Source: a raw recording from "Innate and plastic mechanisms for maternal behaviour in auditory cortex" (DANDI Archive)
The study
Pups away from the nest emit ultrasonic distress calls, and virgin females can come to retrieve them while co-housed with a mother and litter. The authors image calcium in auditory cortex of female mice during tones, pup calls and tempo-altered calls, to ask how much sensitivity to calls is innate and how experience and oxytocin shape it.

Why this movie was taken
It is one of many recordings, not chosen for what it shows. This virgin (C57BL/6) had halorhodopsin, a light-driven inhibitor, in her oxytocin neurons; they were inhibited while slowed calls were played during co-housing. Imaging was 24 h after her first retrieval. Pure tones in half-octave steps were played; sound times are not stored. In vivo two-photon imaging of synapsin-driven GCaMP6f in neurons: a cell brightens as calcium rises with firing. One grey panel, about 0.26 s per frame; 59 s excerpt (raw frames 612-845 of 910), 3-frame running mean (0.8 s), slight smoothing, fixed contrast, gamma 0.7. No motion or bleaching correction; scale not recorded; orientation may be rotated or mirrored.

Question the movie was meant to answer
Which auditory cortex neurons, if any, change their calcium signal while tones are played, and how?

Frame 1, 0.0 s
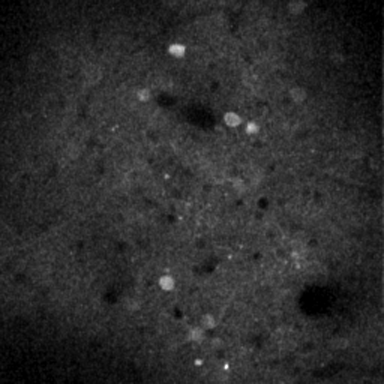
Auditory cortex neurons are held here in a thin optical plane, with GCaMP6f expressed from the synapsin promoter in both excitatory and inhibitory cells. Thalamic input carrying tone frequency normally converges with local recurrent excitation and inhibition, so each tone drives only a sparse set of neurons. Spikes open voltage-gated calcium channels, calcium binds GCaMP6f, and a soma brightens within a few hundred milliseconds, then fades over about a second or less after sparse spiking as calcium is pumped out. The tones test whether such tuned responses exist in this female a day after her first retrieval; one recording cannot isolate the effect of oxytocin neuron inhibition.

At this moment most of the tissue is dim, with diffuse neuropil glow from dendrites and axons, and only about ten somata stand out. One soma beside the elongated vessel shadow has a brighter rim, as expected when the indicator stays out of the nucleus. Several others look filled, including the round cell in the lower half. Indicator inside the nucleus, a cut that misses the nucleus, or calcium still high from recent firing could each give this look; in other cortex nucleus-filled cells respond more weakly (PMC9699699). Brightness at one moment therefore cannot be read as firing or as expression alone. The large dark gaps are probably blood vessels, while small dark discs may be capillaries or unlabelled cell bodies. Tiny bright puncta could be processes or boutons.

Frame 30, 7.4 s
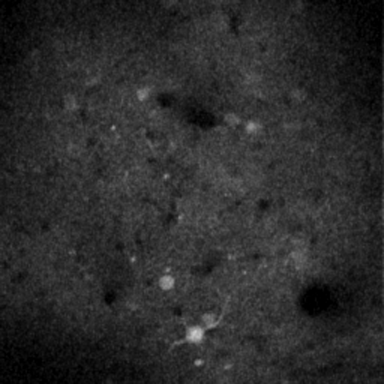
One neuron in the lower half fires strongly here, probably in two bursts. Its soma was dim until about 4.1 s, had lit up with its dendrites by 4.9 s, dipped near 5.4 s, rose higher to a peak near 6.1 s, and is fading by 7.4 s. Its main dendrite follows the same two steps, so spikes probably travelled back into the branches each time and opened calcium channels there. The branches now fade ahead of the soma, as expected of thin processes, which clear calcium faster for their volume. The touching neighbour and the round filled cell stay nearly steady, so this is one cell's activity rather than a focus shift. A thin, straight process just above the round cell brightens in step at 5.9–6.4 s, so it may be another branch of the bursting neuron.

Three other neurons were finishing transients: the uppermost soma faded into the background by about 3.6 s, the rimmed cell beside the vessel settled by about 4.4 s, and the filled soma just beyond it dimmed over roughly seven seconds. Their brightness at the start was therefore largely activity. A small process left of the round cell and a streak above it also flashed between about 2.6 and 4 s. Without sound times, tone-evoked and spontaneous firing cannot be separated.

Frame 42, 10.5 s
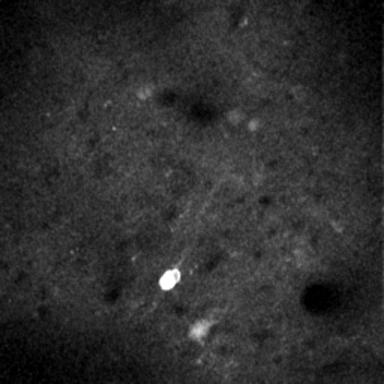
The round cell, filled and steady until now, fires hard, so its filled look did not mean a weakly responding neuron. Its cytoplasmic rim brightens first, around 9.5 s while its surroundings are still sharp, then calcium climbs until the whole soma is off the display scale by 10.5 s. The early ring shows that the nucleus holds less indicator or lags in calcium. A faint process slanting up from it also becomes visible, probably a dendrite carrying calcium from back-propagating spikes.

A second ring appears against it at 10.0 s. It may be a touching neuron firing in synchrony, but the tissue shifts then, and averaging could double one very bright cell.

The earlier burst neuron keeps a bright soma while its branches fade, so its calcium outlasts one brief burst and it may still be spiking. Its later blur, and the loss of the small bright bodies below it, fit the tissue shift, perhaps from the animal moving. Arousal or a tone could therefore drive the new firing.

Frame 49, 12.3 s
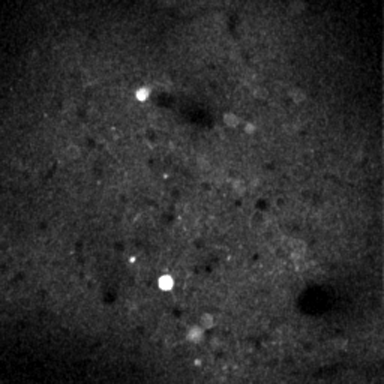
The neuron at the upper end of the elongated vessel shadow, opposite the rimmed cell that dimmed earlier, now fires. Its soma begins to brighten by 10.8 s and is intense by 11.3 s, when a thin process, probably a dendrite, lights up beside it. That process is almost gone by 12.3 s while the soma stays bright, repeating the faster clearance seen in the burst neuron's branches. The rimmed cell and other somata along the vessel change little, so focus alone is unlikely to explain the rise.

The round cell stays off scale, which fits continued spiking or slow calcium clearance; saturation hides which. Its dendrite fades by about 11.3 s. The second ring against it vanishes by 10.8 s and returns as a partial edge during shifts near 12 s, so it was probably averaging, not a synchronous neighbour.

The small process beside it lights up again from 10.8 s, as does a streak above, possibly the same dendrite crossing the plane. The earlier burst neuron brightens by about a quarter around 11 s and then dims; brief renewed firing is possible, but the tissue was still shifted. This staggered activity could reflect successive tones, arousal or spontaneous firing.

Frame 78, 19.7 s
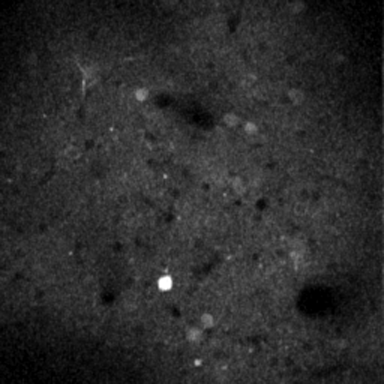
Most of the active neurons are now clearing calcium, while a new one lights up. The soma at the end of the vessel shadow fades steadily from 12.3 s and by about 17 s levels off only slightly above the somata along the vessel, probably near its baseline. The small process beside the round cell is lost by about 16 s, and the burst neuron sinks close to its touching neighbour. These declines take several seconds, longer than the roughly one second I gave for GCaMP6f, so firing probably tapered off or abundant indicator slowed clearance.

The round cell stays off scale, though its saturated area shrinks slightly, hinting at a slow fall from a very high calcium load.

By 18.4 s several branches light up together beyond the vessel-end cell, with a faint glow where they meet. They persist at 19.7 s, after a brief tissue shift has settled, so this is probably calcium in one neuron's dendrites, its soma mostly out of plane. Whether a tone drove it remains unknown.

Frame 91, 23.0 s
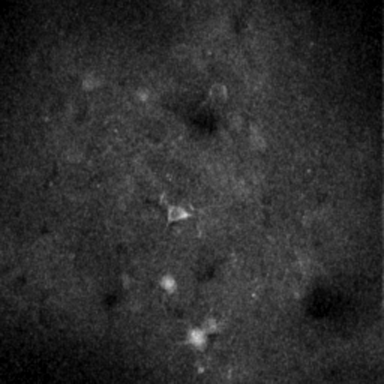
The lower burst neuron fires again, showing that it can be recruited repeatedly. Calcium begins to rise faintly in its dendrites at 20.2 s. By 20.7 s the soma and branching arbor are lit, and the soma peaks near 21.5 s. The far branches then fade first while the soma stays bright, again fitting back-propagating spikes and faster clearance in thin processes. Its touching neighbour stays nearly steady.

The round cell's soma drops below saturation by about 21.5 s and keeps declining, so it is finally clearing calcium. The straight process just above it lights at 20.7–21.3 s, in step with the burst neuron rather than its own falling soma, as it did in that neuron's earlier burst. It is therefore probably a branch of the burst neuron, distinct from the slanting dendrite that lit when the round cell fired. The branches beyond the upper-end vessel cell fade by about 20.7 s.

At 23.0 s a triangular, rimmed neuron with dendrites appears as the tissue shifts in depth: the dark discs and vessel outline change too. It was probably already calcium-rich or is firing, but its onset cannot be dated. A tone or arousal remains possible.

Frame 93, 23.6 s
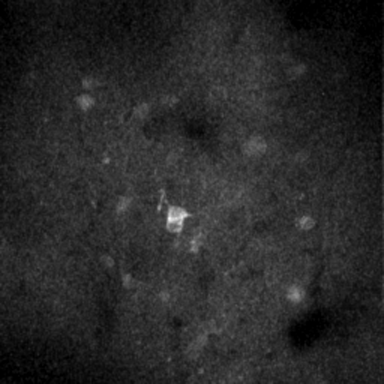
The brain is moving in depth, probably because the animal moved, so the optical plane now cuts a different layer of cells and most of these changes are not firing. The round cell and the burst neuron nearly vanish within 0.6 s, although each had taken seconds to clear calcium. The burst neuron's steady, touching neighbour is lost with them, while the large vessel shadow changes outline and several somata appear together, including one beside that vessel and a rimmed one above it. Simultaneous firing by all the new cells is much less likely.

The triangular neuron stays the brightest cell through the shift, so it probably carries high calcium or abundant indicator through much of its depth. A second rimmed compartment appears against it by 23.6 s; this could be a touching neighbour, a deeper or shallower part of the same soma, or two positions blended by averaging. Movement often accompanies arousal, which alters cortical firing in other work, but neither that nor a tone response can be judged here.

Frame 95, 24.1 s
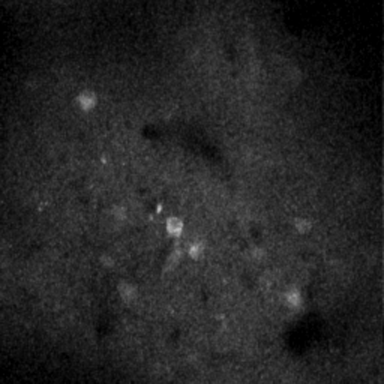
The optical plane is still moving through the cortex, so these changes mostly show new slices of the same neurons rather than new spiking. The triangular neuron loses its pointed process and becomes a single rimmed soma by 24.1 s. The thin process beside it shrinks by 23.8 s from a line to a compact bright spot, as expected if a dendrite lying in the plane is now cut crosswise; calcium clearance alone would more likely dim its whole length. The single soma outline makes two depths of one cell, or two averaged positions, more likely than the touching neighbour I suggested, though that is not excluded.

The soma just below grows brighter and fuller, and a faint tapered body, probably an obliquely cut soma or dendrite, appears beside it. Meanwhile, the pale soma beside the upper vessel disappears and that vessel's shadow lengthens. Such opposite changes fit depth motion; small calcium changes, including tone responses, cannot be separated from it.

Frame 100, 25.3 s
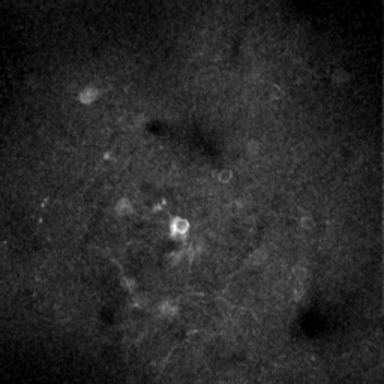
The cortex first drifts slowly in depth, then shifts abruptly, so the optical plane reaches other neurons and dendrites. From 24.3 to 24.8 s the triangular neuron loses its rim and becomes a blurred, filled body, as expected near the edge of a soma, while the soma and tapered body below it blur together. Faint branches enter the lower tissue at 25.1 s. By 25.3 s they are sharper, and a thin ring-shaped neuron appears near the vessel, while the soma above the large vessel becomes a faint outline. So many changes at once fit motion better than shared firing.

The intense ring at 25.3 s is probably the triangular neuron cut through its nucleus, though a neighbour is possible. It probably holds high calcium, but its sudden appearance cannot date spikes. The bright spot beside it has split into puncta, and a faint strand now links them to the ring, supporting a dendrite cut at successive depths. No tone response can be judged.

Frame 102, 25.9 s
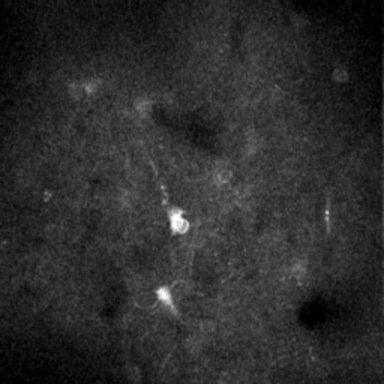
The cortex is still moving through the optical plane, which now crosses two bright neurons and more of their dendrites. A diffuse soma among the lower branches at 25.3 s brightens at 25.6 s and becomes an intense, tapered cell body with two curved dendrites by 25.9 s. It sits where the round cell should lie once the sideways displacement of the large vessel, nearly one cell width, is allowed for; the burst neuron would be farther below. It is therefore probably the round cell, cut through the base of its dendrites. Firing could add to this rise, but the long branches near it disappear, the pale soma left of the triangular neuron fades, and the vessel edges soften, so a new depth explains more.

The triangular neuron grows into a filled body with a ring against its side. The ring weakens as the body enlarges, which could be averaging of two depths, though a touching neighbour remains possible. Its puncta now form a beaded line continuing toward the vessel, which strengthens the case for a dendrite, now lying more in the plane. Neither cell's brightness can be tied to a tone.

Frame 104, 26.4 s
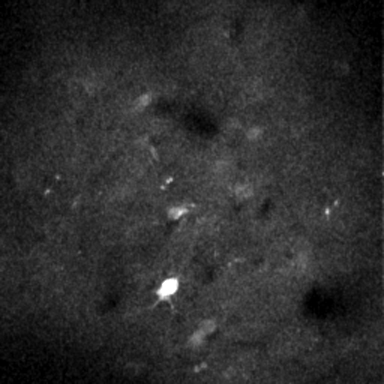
The cortex is probably sliding back toward its original depth, bringing earlier cells back into the plane. The lower neuron swells from a tapered body into an oval soma that is off the display scale by 26.4 s, keeping two thin dendrites. Below it, two pale, touching somata and a pair of small bright bodies appear, and the soma at the upper end of the vessel shadow sharpens. This arrangement matches the round cell, the burst neuron with its neighbour, and the small bodies lost earlier, which supports the intense cell being the round cell.

The round cell had dropped below saturation before the shift, so it may have fired again meanwhile, though a more central cut could also brighten it.

The triangular neuron loses its ring and shrinks to a dim, flattened body with a short process, while its beaded dendrite breaks into separate puncta. These fit cuts near its edge better than sudden calcium clearance. Tone responses remain unreadable.

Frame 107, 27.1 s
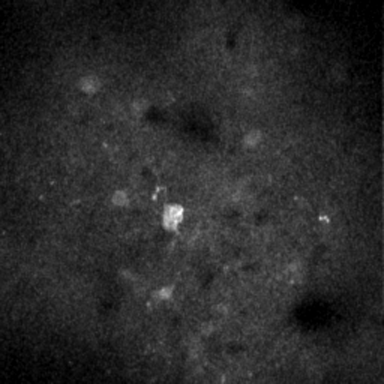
The cortex reverses direction in depth, so the return I described was only brief and the optical plane again leaves the original layer of cells. The round cell loses its two dendrites by 26.6 s, drops below saturation by 26.9 s, and by 27.1 s only a dim, tapered body remains near its place, probably its edge or a neighbour. Earlier this cell took many seconds to clear calcium, so loss within about half a second fits a changing cut, not the end of firing. The pale touching pair, the small bodies and the vessel-end soma fade with it.

Meanwhile the triangular neuron regains a rimmed soma at 26.6 s, then becomes a large, mottled body, while the pale soma beside it and another beyond the vessel return. This exchange supports two sets of neurons at different depths. The puncta beside the triangular neuron join into a hooked strand, again fitting a winding process. Firing or tone responses cannot be separated from this motion.

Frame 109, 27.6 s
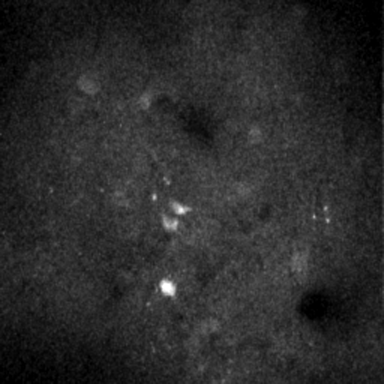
The cortex appears to reverse in depth again, and the optical plane separates what looked like one large mottled cell into two bodies. By 27.4 s the triangular neuron has a smooth upper part and a dimmer lower part. By 27.6 s a gap divides an upper wedge with a pointed process from a lower cup-shaped rim. The lower soma stays single meanwhile, so averaging of two positions explains this less well, and I now favour two adjacent neurons over the single cell I preferred earlier. Two lobes of one obliquely cut soma remain possible.

The lower soma, probably the round cell, goes from a dim tapered body to a compact one off the display scale within about 0.5 s, briefly showing a faint process below at 27.4 s. A more central cut through a calcium-rich cell probably explains this, since the pale soma beside the triangular neuron fades and the vessel shadows change outline together. A fresh burst could contribute, but neither it nor a tone response can be separated from motion.

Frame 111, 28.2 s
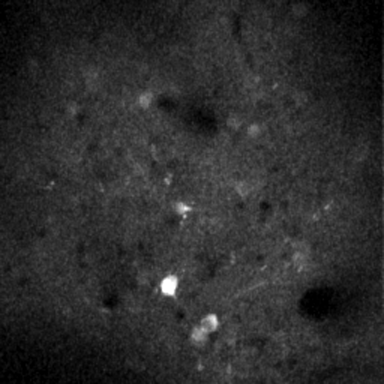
The cortex keeps moving back toward its original depth, and this return looks more complete than the one near 26.4 s. One soma of the lower touching pair appears as a thin ring by 27.9 s, and by 28.2 s both are clear, probably the burst neuron and its neighbour, with the small bodies below them. The upper-end vessel soma and the dark discs sharpen too, so refocusing explains most of this brightening. The ringed upper cell, the neighbour, is nevertheless about twice as bright as it was in the settled plane before the shift, so it may have fired meanwhile. No branching arbor lights beside the pair, which gives no sign of a fresh burst in the burst neuron.

The round cell widens and stays off scale. It had dropped below saturation before the shift, so with its old neighbours back in view, renewed firing during the shift becomes more plausible, though unproven.

Beside the triangular neuron, the cup-shaped body vanishes by 27.9 s while the wedge persists, further supporting two cells. The wedge then shrinks and puncta appear below it, probably cut processes. A faint straight neurite appears near the large vessel. Tone responses remain unreadable.

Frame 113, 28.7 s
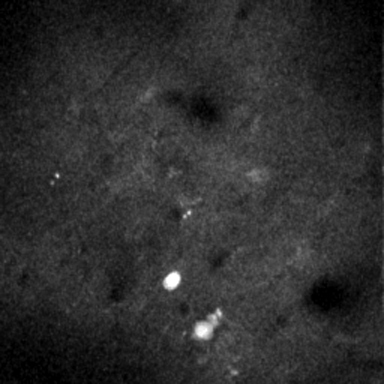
The cortex has not settled at its original depth: the optical plane shifts sideways and carries on through the layer, so the return I described at 28.2 s was only a passing match. In the touching pair, the upper soma loses its ring and by 28.7 s leaves a short chain of small bright bodies, probably its edge and the base of a dendrite. Its lower partner, probably the burst neuron, meanwhile goes from a dim outline to a bright, filled soma. The opposite changes in adjoining cells show that a new cut contributes, but the burst neuron becomes two to three times as bright as its quiet level before the shift, so it has probably also fired.

The round cell stays off scale and becomes a smooth oval, losing its pointed corner, probably where a dendrite emerged. The triangular neuron's wedge thins to a faint forked strand, while two puncta below it stay bright, as expected of processes crossing the plane. The upper-end vessel soma smears and the straight neurite is nearly lost, so tone responses remain unreadable.

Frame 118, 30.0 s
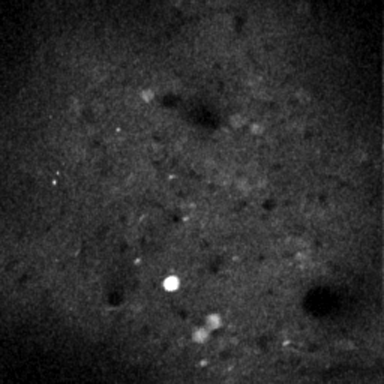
The cortex is settling, and the optical plane again holds the original layer, or one very close to it, so calcium can be compared with the time before the shift. The lower pair, small dark discs and somata around the upper vessel sharpen by 29.4 s and then stay nearly in place; the 28.7 s departure was brief.

Both cells of the touching pair carry raised calcium. The upper one, which stayed steady through both earlier bursts of its partner, is about twice as bright as before, and the burst neuron is also above its quiet level; both dim steadily by 30.0 s. Somata along the vessel are back at their usual brightness, so a changed cut is a poor explanation, and both cells probably fired during the shift. The small process left of the round cell and the streak above it also flash together near 29.4 s, as they had around 3.6 and 11 s.

The round cell changes from oval to round and stays off scale. With its old neighbours back at the same depth, its recovery from below saturation before the shift is probably renewed firing. Movement and arousal are plausible common drivers, and a tone cannot be excluded.

A bright process near the large vessel appears around 29.2 s and fades to a thin strand, probably a neurite crossing the plane.

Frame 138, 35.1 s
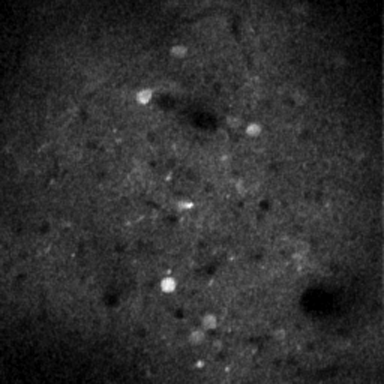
Several neurons become active in turn while the cortex is nearly steady, so activity can be judged again. The filled soma beyond the rimmed cell rises first, from 32.2 s to a peak near 33.0 s, and a short process above the round cell lights at 33.0 s, probably a dendrite. Both begin while the dark discs and the punctum beside the round cell are unchanged, so new calcium entry explains them better than motion. The uppermost soma, seen fading at the start, reappears at 33.3 s and peaks near 33.8 s. A small shift begins just then, since that punctum vanishes and thin streaks appear, but the soma's smooth fade over the next two seconds resembles its first transient, so it probably fired.

The soma at the upper end of the elongated vessel brightens from 34.6 s and peaks near 35.1 s, probably firing, as the punctum returns. The filled soma dips near 34 s and recovers, which the same shift may explain. The rimmed cell between it and the vessel stays flat.

The round cell gradually falls below saturation, fitting slow clearance of a heavy calcium load. The clustered onsets at 32–33 s could reflect shared tone input, arousal or chance.

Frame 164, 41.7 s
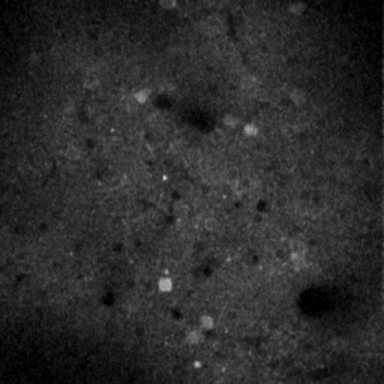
Most of the recently active neurons are clearing calcium, while the cortex also seems to drift slowly in depth. The uppermost soma is nearly gone by 36.1 s, and the short process above the round cell fades smoothly over about three seconds, disappearing by 38.4 s. The soma at the upper end of the elongated vessel dims steadily; the filled one beyond the other end holds until about 36 s, then falls. The upper cell of the touching pair slowly nears the brightness it had before the large shift. The round cell continues its long decline, with no sign of another burst.

Somata enter at the tissue's upper edge and some dark discs change, so drift may add a little to these losses, but their gradual, cell-by-cell timing fits calcium clearance better. A punctum and thin neurite above the round cell sharpen at 37.4 s, which drift or a brief calcium rise could explain.

At 38.4 s a streak lights against the lower cell of the touching pair and is faint by 39.4 s. This could be a brief dendritic calcium rise, but the tissue blurs then. No clear tone response stands out.

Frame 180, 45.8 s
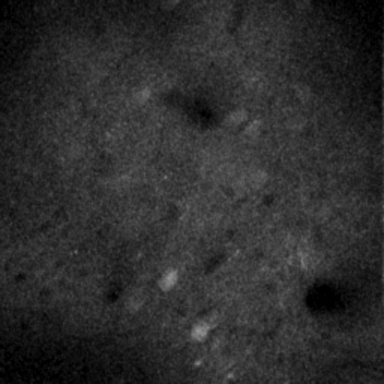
The local network is fairly quiet until about 45.1 s, then the cortex moves again. The round cell's long decline has nearly stopped: it stays well above its neighbours but changes little through 45.1 s. It has probably cleared most of its calcium load, leaving a bright baseline from abundant indicator, although low-rate firing could also hold it there. The two somata at the ends of the elongated vessel change little. A faint, straight neurite near the touching pair is visible whenever the tissue is settled, so it is probably a lasting dendrite or axon rather than a brief transient.

Small shifts at 43.0–43.8 s dim the bright punctum above the round cell, and the lower touching soma flickers, so neither change reports firing reliably. By 45.8 s the round cell and dark discs stretch along the same diagonal, fine processes blur, and the touching pair resembles one bright, streaked body. Shared distortion means movement, probably by the animal, not a synchronous tone response.

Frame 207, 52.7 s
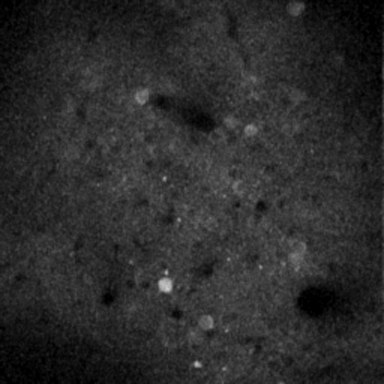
The round cell fires strongly again as the cortex settles, probably in a burst. It is smeared and moderately bright at 47.1 s, off scale by 47.6 s, then falls steadily through 52.7 s. Refocusing alone would not explain this, because the settled cell was below saturation before the movement and its decline continues while nearby somata stay sharp. A thin process slanting up from it lights at 47.6–48.1 s and is gone by 49.2 s, as expected of a dendrite clearing calcium faster. It takes the path of the process that lit when the cell fired near 10 s, so it is probably this cell's own dendrite.

The soma leaves saturation within about two seconds, against nearly twelve after its firing at 9.5 s. The same cell with the same indicator can therefore clear calcium quickly, so the earlier plateau probably needed continued spiking, or a much larger load, rather than slow indicator alone.

Branches beyond the upper-end vessel cell, probably those seen at 18.4 s, also flash at 47.6–48.1 s. The round cell has now brightened around several movements, so arousal is a plausible driver, though a tone or chance remains possible.

By 52.7 s the lower touching cell is nearly lost while its partner shows a rim and a punctum appears above the round cell, probably renewed depth drift, which may exaggerate the round cell's latest dimming.

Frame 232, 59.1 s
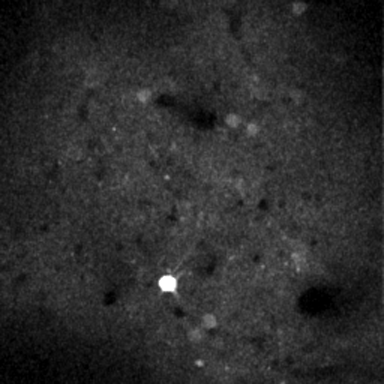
The round cell fires another strong burst, the clearest of the recording. It stays below saturation through 57.1 s, but by 58.1 s its soma is off scale and a long, branching dendrite is lit, running continuously from it. The faint ring-shaped neuron nearby is present at both times, so a focus change alone cannot explain this. By 59.1 s the far dendrite has faded while short stubs at the soma remain, fitting back-propagating spikes and faster clearance in thin branches. The direct connection identifies the slanting process seen near 10 and 48 s as this cell's dendrite.

Earlier, the rimmed cell at the lower end of the vessel, quiet since the start, fires: its soma rises from 53.8 s to about four times its resting brightness by 54.3 s. Short dendrites light at its base, and a long, thin neurite beyond its filled neighbour lights with it. The neighbour itself hardly changes and these dendrites fade within about half a second, so this is calcium entry, not drift. A smaller second rise near 55.3 s slows its decline, perhaps from further spikes. Distant short branches flash from 54.3 s. The lower touching cell's brief rise coincides with softened tissue and is ambiguous.

The round cell's repeated bursts show strong recruitment, but without sound times they cannot be called tone responses.

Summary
In auditory cortex, tone input and local circuits recruit a few neurons at a time; their spikes admit calcium, which brightens GCaMP6f. Most cells here stayed dim while a few fired at staggered times. The burst neuron, the lower of a touching pair, lit its soma and dendrites in two steps at 4.9 and 6.1 s and again at 20.7–21.5 s. The round cell rose at 9.5–10.5 s, stayed off scale for nearly 12 s, and fell below saturation by about 21.5 s. Different neurons sit at the two ends of the elongated vessel: the upper-end one fired near 11.3 and 35.1 s, the rimmed one at the other end was active at the start and fired at 54.3 s, and the filled soma beyond it rose at 33.0 s. The uppermost soma was bright at the start and again near 33.8 s.

From about 23 to 29 s the cortex moved in depth and sideways, bringing other neurons into the plane, including the triangular one, so individual changes could not be judged. When the original layer returned, the round cell and both cells of the touching pair were brighter than their settled levels, so they probably fired meanwhile. The round cell cleared slowly until about 45 s, then fired at 47.6 s after another movement and at 58.1 s, when its dendrite lit.

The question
The movie answers this partly. It shows which neurons changed calcium during the tone session: the round cell (9.5–10.5, 47.6 and 58.1 s, probably also during the shift), the burst neuron (4.9–6.1 and 20.7–21.5 s, probably 28.7 s), its touching neighbour (raised at 28–30 s), the upper-end neuron (11.3 and 35.1 s), the rimmed cell (fading by 4.4 s, firing at 54.3 s), the filled soma (33.0 s) and the uppermost soma (fading by 3.6 s, returning near 33.8 s). Most rises were followed by a decline over seconds or longer, while most neurons showed no clear change. The movie does not show that tones caused any of this, because sound times are missing and spontaneous firing or arousal could produce the same transients. In another recording of this field, made while altered pup calls were played, the round cell, both vessel-end cells, the filled soma and the touching neighbour also showed transients, so their activity is not special to tones. Most changes at 23–29 s and around 45–47 s are movement. Frequency tuning and the effect of oxytocin neuron inhibition cannot be assessed.

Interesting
1. The round cell's calcium stayed off scale for nearly 12 s after 9.5 s, but for under 2 s after 47.6 s. Heavy indicator expression that buffers calcium would be the same both times, so continued spiking, or a much larger load, probably made the long plateau. I am moderately sure, because saturation hides the peak. Simultaneous cell-attached recording would separate them.

2. Dendrites lit with the soma but faded first, in the burst neuron (4.9–7.4 s, 21.5 s), the rimmed cell (54.0–54.8 s) and the round cell (58.1–59.1 s). Back-propagating spikes with faster clearance in thin branches fit well, although thin processes also sink into background sooner. I am moderately sure. Faster imaging, unsaturated and normalised to baseline, would test it.

3. The round cell, and after 23–29 s both cells of the touching pair, were brighter once movement ended, and the round cell brightened again after 45–47 s, suggesting a link to movement or arousal. In other mice, a subset of auditory cortex neurons follows brief whisker and body twitches, which loud tones can also trigger (PMC13326863), so movement and sound are hard to separate here. Confidence is low: there were few events, and the round cell's rise at 9.5 s began before visible displacement. Tracking running and pupil size, with volumetric imaging and a calcium-insensitive marker, would separate firing from depth motion.

